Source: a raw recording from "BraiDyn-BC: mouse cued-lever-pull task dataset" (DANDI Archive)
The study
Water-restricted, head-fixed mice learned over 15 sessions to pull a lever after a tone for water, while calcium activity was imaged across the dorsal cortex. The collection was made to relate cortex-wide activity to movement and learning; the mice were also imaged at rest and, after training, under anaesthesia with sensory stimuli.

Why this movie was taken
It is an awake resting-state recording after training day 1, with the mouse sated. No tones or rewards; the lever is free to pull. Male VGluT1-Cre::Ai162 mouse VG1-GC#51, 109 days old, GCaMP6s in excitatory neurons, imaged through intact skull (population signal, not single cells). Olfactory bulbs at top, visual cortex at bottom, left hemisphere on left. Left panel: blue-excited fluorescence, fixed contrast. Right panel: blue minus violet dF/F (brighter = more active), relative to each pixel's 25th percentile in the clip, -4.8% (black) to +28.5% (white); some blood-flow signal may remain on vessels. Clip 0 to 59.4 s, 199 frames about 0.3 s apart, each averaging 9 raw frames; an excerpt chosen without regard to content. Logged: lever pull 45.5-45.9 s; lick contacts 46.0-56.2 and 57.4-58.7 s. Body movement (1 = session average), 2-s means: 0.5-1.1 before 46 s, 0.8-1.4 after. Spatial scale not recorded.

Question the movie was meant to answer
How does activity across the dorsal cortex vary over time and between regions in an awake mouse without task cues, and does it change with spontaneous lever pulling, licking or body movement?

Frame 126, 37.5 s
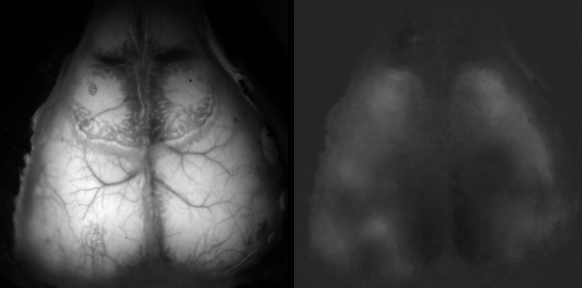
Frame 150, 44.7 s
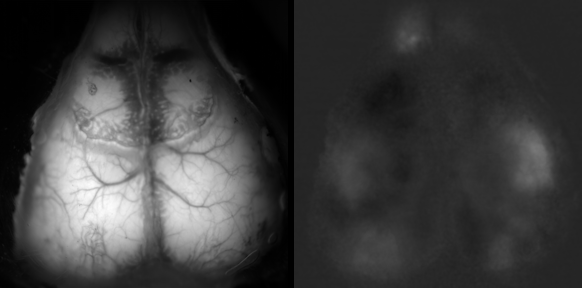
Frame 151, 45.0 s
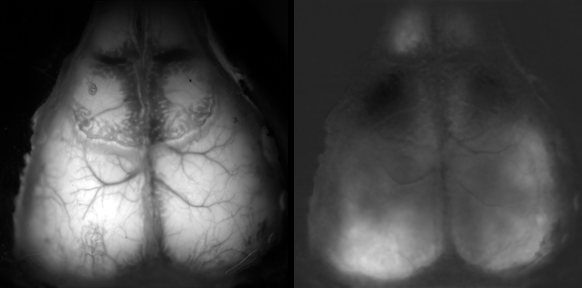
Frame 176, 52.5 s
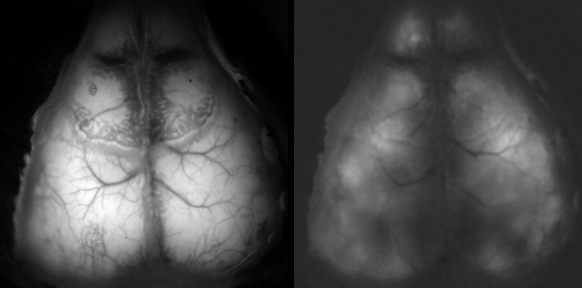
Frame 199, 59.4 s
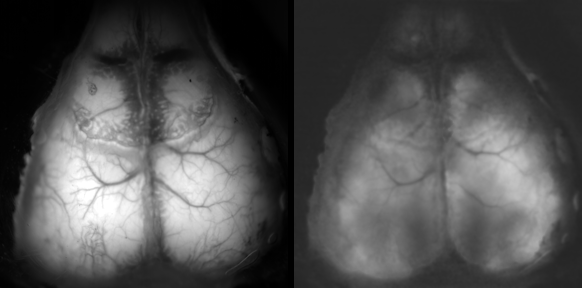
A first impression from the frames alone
Anterolateral frontal cortex is locally suppressed while the rest of cortex activates around the pull. At 45.0 s and still at 45.6 s, during the logged pull, a compact frontal patch lies below reference, clearly on the left and weakly on the right, while posterior and medial cortex is strongly active. It stays near reference until about 46.8 s, after licking begins. The same region was among the strongest in many earlier surges. A motor build-up would predict the opposite. Active inhibition, withdrawal of thalamic drive, or a command confined to deep or sparse cells are guesses; this is one pull.

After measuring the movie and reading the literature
Front-side cortex sits out a movement-related surge
As a resting mouse became active, pulled a lever and began licking, almost all of its upper brain surface lit up, but two patches at the front sides stayed quiet for about two seconds; a second mouse showed the same in most of its strong movement bouts, but most pulls and movements in the movies did not.

At 45 s this resting mouse became active. Visual cortex rose first, forelimb and medial cortex followed, the lever moved at 45.5 s and licking began at 46.0 s. Two anterolateral frontal patches did not join. The left fell from 1.1% at 44.1 s to -2.9% at 45.3 s, was back near zero by 46.8 s and joined by 47.7 s; the right stayed near zero. A search that chose no region in advance found this patch the lowest relative to cortex in 10 of 10 frames from 45.0 to 47.7 s, at -9.2 to -15.4; in 20 earlier surge frames nothing was lower than -8.2. Image shift, saturation and repeated frames do not explain it.

'Suppressed' is too strong. In raw blue fluorescence the patch is flat. The negative values and most of the left-right difference come from a rise of up to 2.6% in the estimated violet signal, and troughs between earlier surges were lower. What is seen is failure to join, at trough level. Whether the violet rise hides a true calcium fall cannot be told.

It is not a signature of pulling: 53 of 59 scored pulls in four other awake movies lack it, including 17 of 17 in another resting mouse, and similar, shallower sparing occurred at 4.2-5.7 s without pull or lick. It does recur in rec_16130657, a different resting mouse, in 3 of 4 strong movement bouts; but in 0 of 8 strong bouts in two task movies, and 0 of 6 milder bouts in rec_16131014. So it is neither a pull rule nor a movement rule; clear examples come from two of four mice.

The best reading, at about 55%, is a state change that leaves this area out. PMC10592480 reports that anterior lateral frontal cortex fluctuates strongly at rest, quietens more than 2 s before locomotion and shows minimal net activation while sensory areas light up. In this clip its 2-s SD did fall, from 4.25 to 2.45 before the pull and 1.08 after. But across all movement bins in five awake movies that variance link was weak (r -0.29 to +0.04), and other regions quietened too, so that part is not established here. The kind of movement, pupil state and circuit cause are untested.

The source paper, in the text read, does not describe the event; its Fig. 7 concerns task pulls. What is left as new is narrow: in one bout, unrewarded licking began about a second before this area rose, whereas ALM units mostly show excitation at licking. One event at 0.3 s per frame cannot settle that. Aligning resting lick and movement bouts across the 25 mice, with video and the violet channel, would.

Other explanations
1. Pull-specific inhibition or withdrawn thalamic drive, about 7%. For: decline precedes the pull; compact and bilateral. Against: 53 of 59 pulls in other awake movies lack the pattern, including 17 of 17 in rec_16131014; similar, shallower sparing at 4.2-5.7 s without pull or lick; no fall below reference in blue. As the circuit cause of a state effect, untested.

2. Violet-correction or blood-flow artefact. Whole effect about 5%; the negative sign about 60%. Explains the sign and left bias, not the failure to rise in raw blue.

3. A posterior visual or arousal event that spreads forward variably, about 20%. For: visual cortex leads at 45.0 s; the 5.1-5.4 s event; absence in many bouts. Against: forelimb and medial cortex joined while the patch did not.

4. A particular kind of movement or posture that does not engage this area, about 10%. For: clear in one mouse and absent in task bouts. Untested without video.

5. Command in deep or sparse cells unseen by the population signal. Compatible, untested.

6. Drift, saturation or slow indicator decay, under 3%. Shift 0.04 px or less; unsaturated; same pixels reached 17.5% earlier.

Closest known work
Nearest: PMC10592480 (opened; wide-field neuronal imaging in spontaneously behaving mice). Same: anterior lateral frontal cortex fluctuates strongly at rest; its variance starts falling more than 2 s before locomotion; hindpaw and visual cortex activate with 'only minimal net activation of anterior lateral frontal regions'. Differs: wheel locomotion and averages. Left as new: one pull-and-lick bout in which the area stays at trough level for about 2 s.

PMC9671502 (opened; self-initiated lever pulls). Same: a negative phase from about 5 s before isolated pulls. Differs: rewarded, trained pulls; the passages read do not describe a frontal patch left out of a surge.

PMC8285666 (opened). Same: transient orofacial cortex suppression before licking, also in spikes. Differs: evoked by a trained whisker cue and serving to withhold licking.

PMC10255067 (opened). ALM units in spontaneous licking and pulling: most responsive putative pyramidal cells enhanced at licking, 15% suppressed. This runs opposite to a flat population at lick onset.

PMC10120783 (opened). Anterior M2 becomes more correlated with cortex at locomotion start; no such sparing in the passages read.

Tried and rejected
Pull-locked suppression: a fall of the patch while the rest rose by more than 1% occurred in 3 of 59 scored pulls, all in rec_16130657, and in two of those three (8.3 and 39.8 s) the patch was still high (8.2 and 7.2%).
General movement rule: rejected; 0 of 8 strong bouts in the task movies. Patch-minus-global against movement was weak in the other three awake movies (-0.18, -0.18, -0.39; p 0.27, 0.43, 0.07). Medial frontal cortex minus global shows similar movement correlations (-0.41 to -0.91), so that measure is not specific to the anterolateral patch.
Variance quenching as a movement effect: not supported across all bins.
True drop below baseline: not supported in raw blue or after regression.
Left-sided effect tied to the right paw: not supported in blue.
Motion, saturation, repeated frames: excluded.

